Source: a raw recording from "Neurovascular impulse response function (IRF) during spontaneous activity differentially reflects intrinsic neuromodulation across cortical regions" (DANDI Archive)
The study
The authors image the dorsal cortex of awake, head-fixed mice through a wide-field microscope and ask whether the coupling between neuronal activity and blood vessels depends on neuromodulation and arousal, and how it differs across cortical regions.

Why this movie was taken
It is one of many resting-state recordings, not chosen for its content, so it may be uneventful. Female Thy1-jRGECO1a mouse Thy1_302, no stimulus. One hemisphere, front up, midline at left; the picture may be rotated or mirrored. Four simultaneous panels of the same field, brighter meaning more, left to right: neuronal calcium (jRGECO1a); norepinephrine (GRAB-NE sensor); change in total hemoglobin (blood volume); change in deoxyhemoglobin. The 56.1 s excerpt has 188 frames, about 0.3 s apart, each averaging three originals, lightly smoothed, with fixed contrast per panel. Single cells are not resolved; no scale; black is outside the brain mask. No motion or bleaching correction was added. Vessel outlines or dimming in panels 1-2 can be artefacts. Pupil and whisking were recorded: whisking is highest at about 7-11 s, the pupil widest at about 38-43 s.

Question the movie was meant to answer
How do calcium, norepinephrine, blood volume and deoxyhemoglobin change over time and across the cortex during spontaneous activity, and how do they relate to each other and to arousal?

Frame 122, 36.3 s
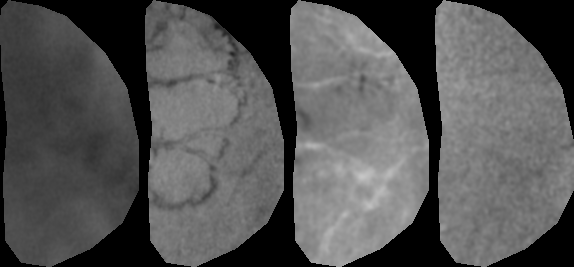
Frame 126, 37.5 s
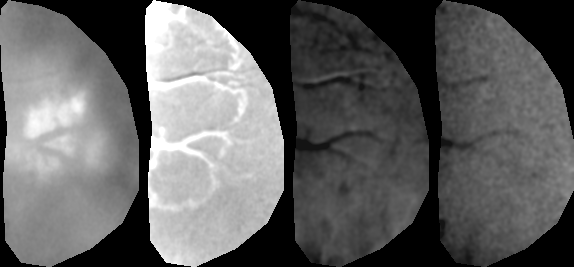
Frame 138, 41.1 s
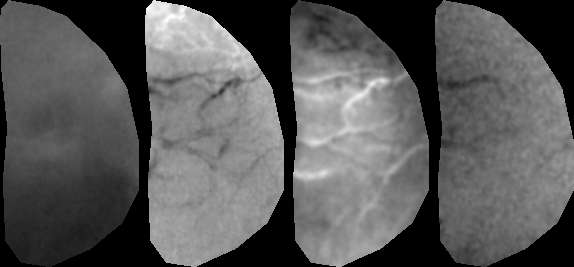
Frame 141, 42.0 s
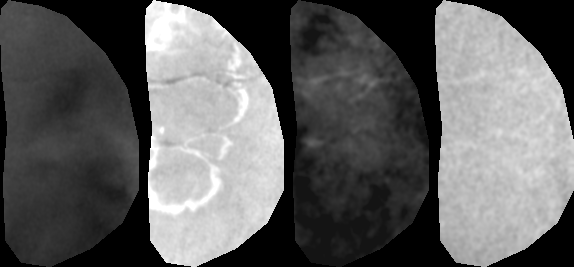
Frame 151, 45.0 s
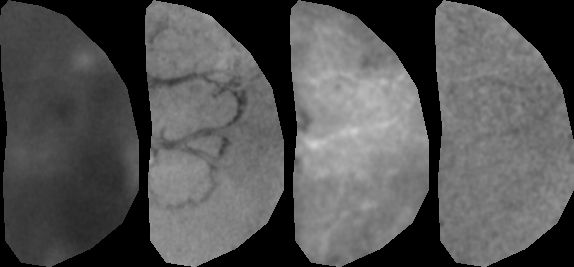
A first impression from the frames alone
Diffuse norepinephrine signal exceeds what hemoglobin predicts around the widest pupil and outlasts neuronal firing. Seen: GRAB-NE jumps at 37.5 s, remains raised while blood refills at 38.4-39.9 s, and is still high at 41.4-43.2 s when calcium is dark, returning near its usual level by 44.7-45.0 s. The notes put the excess over the hemoglobin prediction at about 0.8-1.5%. It is the only period in which GRAB-NE and blood volume clearly part, and it matches the pupil timing. Established: locus coeruleus activity and pupil size often rise together. Inference: a diffuse release outlasting the cortical burst. It is also notable that no such excess was identified around peak whisking (7-11 s), so whisking and pupil may mark different arousal components here.

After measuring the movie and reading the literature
Norepinephrine signal rises with pupil, outlasts calcium burst
When this resting mouse's pupil widened most, the norepinephrine sensor brightened across the whole imaged hemisphere by about 1% more than blood changes predict and stayed raised for about 4 s after the calcium burst, whereas bursts without pupil widening left no clear tail; no inactive-sensor control was available, so that it is norepinephrine is inferred.

First, what could not be tested: no dead-sensor or GFP movie exists here and raw images were unavailable for registration. That the excess is norepinephrine is therefore inferred. One measurement also goes against generality: once calcium lags are modelled, none of three pupil peaks in other movies keeps a robust tail.

At about 37.5 s this resting mouse enters an arousal event. Cortical calcium climbs to +9.4%, blood volume dips and then fills, and the pupil widens from about 0.27 to 0.39 of eye diameter. Elsewhere in the clip the norepinephrine channel is close to an inverted copy of blood volume (R2 0.75). During the event it exceeds that relation by 1.1% on average and 1.8% at peak, over practically every non-vessel pixel; no other 7.2 s stretch exceeds about 0.3%. Hemoglobin lags, nonlinear terms and a motion proxy leave 0.95-1.14%. State matching keeps the early excess but gives only about 0.5-0.65% late.

The first reader needs two corrections: a smaller diffuse excess occurs at 4.6-5.9 s, before peak whisking, and the raw peak at 42 s is more than half a blood-volume trough.

During the burst, including calcium halves the excess (1.48 to 0.68%), and the group reports 3-9% leakage of the red sensor into this channel. Leakage cannot explain the tail: calcium is below baseline, yet 0.84-1.00% remains under four models. Four other calcium bursts in the clip, without comparable pupil widening, serve as an internal control. With calcium and hemoglobin accounted for their tails are -0.11 to 0.22%, against 0.84% here; with hemoglobin alone one reaches 0.51%.

The pupil link repeats in 4 of 4 other movies with pupil traces (pooled r 0.72, p 0.0002; 0.56 after removing calcium and drift), although single movies are mostly not significant and only three mice are involved. The tail is clear at two of three other pupil peaks with hemoglobin plus calcium, marginal at one, and not robust with calcium lags. Prolonged release, clearance and sensor decay cannot be separated. A whisking/pupil split rests on one episode.

This is expected biology: GRAB-NE follows the pupil in visual cortex (nearest paper opened), noradrenergic axons lead dilation by about a second and carry a dorsal-cortex-wide state signal. The source record treats high NE and large pupil as high arousal; its paper was not accessible. GFP alone can change about 1% at locomotion onset. I judge this a sound example of a known relationship, selected from the run's most pupil-variable half, with a tail that needs a control sensor.

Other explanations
1) Residual hemoglobin absorption. For: -0.75 %/uM at zero lag; vessels remain in residual maps. Against: excess at both high HbT (39-40 s) and low HbT (42-44 s), and after Hb lags. A control fluorophore would decide. About 12% as main cause.
2) jRGECO1a crosstalk into the 470 nm channel. For: the group measured 3-9%; 9% of a 9.4% calcium peak is about 0.85% (my arithmetic). Against: calcium is mostly below baseline at 41.4-44.4 s; calcium bursts of 6.1 and 6.8% give Hb-only near-peak residuals of only 0.57 and 0.25% and no tail. About 45% that it contributes to the burst phase; under 5% as whole cause.
3) Flavoprotein or pH effect on green fluorescence: unmeasured. Its usual course (my knowledge) fits a tail poorly, and 4 bursts lack one. About 8%.
4) Motion. Proxy correlation 0.06-0.17; excess 1.14% with it included. No registration possible. About 3%.
5) Separate whisking and pupil components: residual-whisking r 0.18 here and 0.06-0.48 in the four others. One episode; cannot tell.

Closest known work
Nearest: PMC10089924 (opened), Reitman et al. 2023: GRAB-NE with approximate hemodynamic compensation tracks pupil in mouse visual cortex. Same: sensor and pupil link. Differs: two-photon, one area. Left as new: only a hemisphere-wide example with calcium and hemoglobin recorded together, and the post-burst tail.
PMC5105162 (opened), Reimer et al. 2016: noradrenergic axons rise with dilation, leading pupil by 0.98 s. Axons, not released NE.
PMC10238096 (opened), Collins et al. 2023: noradrenergic axons share a dorsal-cortex-wide state signal tracking pupil and whisker bouts. Axonal calcium; argues against a strict whisking/pupil split.
PMC11177117 (opened): imaging method, crosstalk 3-9%; ACh sensor.
PMC12119086 (opened): GFP alone changes about 1% at locomotion onset and several GRAB signals resembled it; this counts against any claim without a control.
PMC12828892 (not opened; abstract opening only): LC stimulation, pupil, EEG.

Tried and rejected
Hb-only, quadratic and Hb-lag models; calcium at zero lag, lagged, and low-passed (tau 0.5-8 s leaves a 0.53-0.75% tail); state matching; motion proxy; front-to-back maps; held-out bursts; pooled shift test, with drift removed. Calcium-lag models went against the tail in other movies; they fit poorly there (rec_16124034 burst residuals -1.06 and -0.29%, trained without its large bursts), so they are weak evidence but not dismissed. rec_16124021 and rec_16124037 had no isolated pupil peak for tail tests; rec_16124028 has no behaviour trace.
Could the processing make it? Averaging three frames (0.3 s) and 1 px smoothing cannot make a 4 s diffuse tail. Fixed contrast clips few pixels except HbT in frame 141. Drift was checked in the pooled test. The clip is 564 of 6000 frames from the half with most pupil variation, so the event was favoured by selection and its frequency is unknown. Imperfect upstream hemodynamic correction could contribute.

